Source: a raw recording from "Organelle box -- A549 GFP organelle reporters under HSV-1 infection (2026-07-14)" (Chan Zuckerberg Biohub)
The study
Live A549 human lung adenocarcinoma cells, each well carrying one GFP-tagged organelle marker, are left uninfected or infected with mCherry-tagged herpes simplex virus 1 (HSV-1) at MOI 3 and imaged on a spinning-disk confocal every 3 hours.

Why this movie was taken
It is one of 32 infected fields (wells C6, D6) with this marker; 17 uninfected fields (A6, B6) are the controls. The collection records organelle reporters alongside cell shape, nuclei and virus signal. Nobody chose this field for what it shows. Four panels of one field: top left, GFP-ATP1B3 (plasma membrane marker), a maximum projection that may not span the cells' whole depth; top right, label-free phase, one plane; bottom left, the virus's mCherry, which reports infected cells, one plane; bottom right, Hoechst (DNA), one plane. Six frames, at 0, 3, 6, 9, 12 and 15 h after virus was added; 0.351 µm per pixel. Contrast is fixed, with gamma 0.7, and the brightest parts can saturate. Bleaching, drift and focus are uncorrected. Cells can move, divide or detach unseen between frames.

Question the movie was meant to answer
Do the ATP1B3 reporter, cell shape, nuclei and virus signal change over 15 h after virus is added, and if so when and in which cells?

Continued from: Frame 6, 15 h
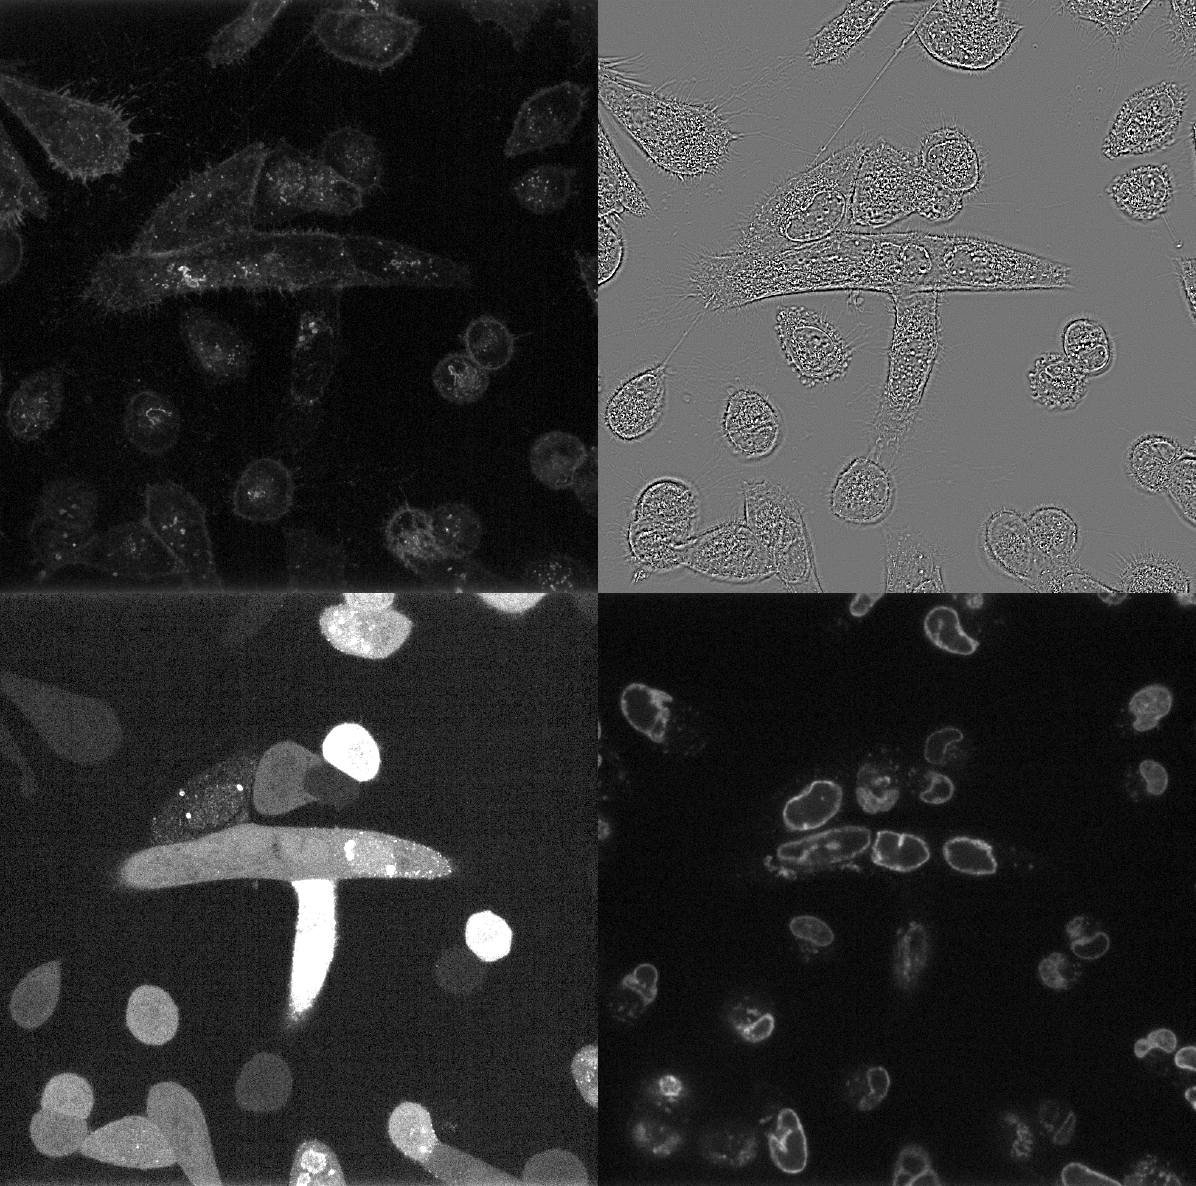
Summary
ATP1B3 reports the surface of an A549 sheet whose cells adhere to each other and the substrate while HSV-1 enters and begins expressing its genes. At 0 h most cells are spread, with ATP1B3 at contacts and in puncta. By 3 h some contract and leave retraction fibres, and by 6 h the sheet separates, just as mCherry first rises in two places. Uninfected fields instead spread and close their gaps. By 9 h several cells express mCherry at very different levels, and many nuclei have chromatin rims around hollow centres, some while mCherry is absent or barely detectable. That fits expanding viral replication compartments, with the reporter lagging infection. One division seems to fail, leaving two small nuclei in one cell. By 12 h several cells in a band share one nearly even signal, suggesting fusion, and mCherry puncta mark some nuclei. By 15 h these become larger foci, late cells switch on, and ATP1B3 forms coarse internal clusters. Most cells are then contracted or rounded, but many remain attached, and both members of an isolated blebbing pair express mCherry.

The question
Yes, all four readouts change. Shape changes first (3–6 h, mostly before visible mCherry). Virus signal starts at 6 h and is clear at 9–15 h. Nuclei become hollow in many cells from 9 h; one nucleus was already hollow at 6 h as its cell turned positive, while other early rims were confounded by focus. ATP1B3 loses continuous contact lines by 6 h and gathers in coarse structures in several positive cells by 9–15 h. Three uninfected fields show neither contraction nor gap-widening, and two other infected fields, one from each well, contract the same way, so the shape change follows virus addition. Cellular ATP1B3 falls about 40% by 6 h and 70% by 15 h, against 12–22% and 16–28% without virus, so bleaching explains only part; reduced synthesis, lost contacts and rounding are left. Coarse ATP1B3 clusters alone are not specific, since some uninfected cells have them. Because negative cells also contract and dim, this field cannot separate infection below detection from a response to neighbours or inoculum, and 3-hour gaps make some cell identities uncertain.

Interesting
1. mCherry takes two forms: cell-filling, or nuclear puncta with little diffuse signal in the band's upper neighbour (12–15 h). The band combines both, with puncta confined to one end. Other cells here, and in another field of each infected well, also combine them, so this is a recurring pattern rather than one odd cell. Its cause could be infection stage, mixed virus, or aggregation of a tagged protein, which some capsid-protein (VP26) tags cause [PMC3432071]. Identify the tagged protein and stain for capsid and ICP8.

2. Fusion is selective: the band mixes contents while the brighter abutting cell keeps a sharp border through 15 h. Sharing is likely, but the barrier's basis is unknown. Photobleach one end of the band, image junctions in 3D and block glycoproteins gB or gH.

3. The blebbing cell below the band stays mCherry-negative and contracted to 15 h, with a small oval nucleus that never becomes hollow. Uninfected fields show no such contraction, so it could be uninfected but responding to its neighbours or the inoculum, or abortively infected; I am unsure. Stain the same cell for ICP4, ICP8 and cleaved caspase-3, comparing UV-inactivated-virus wells.

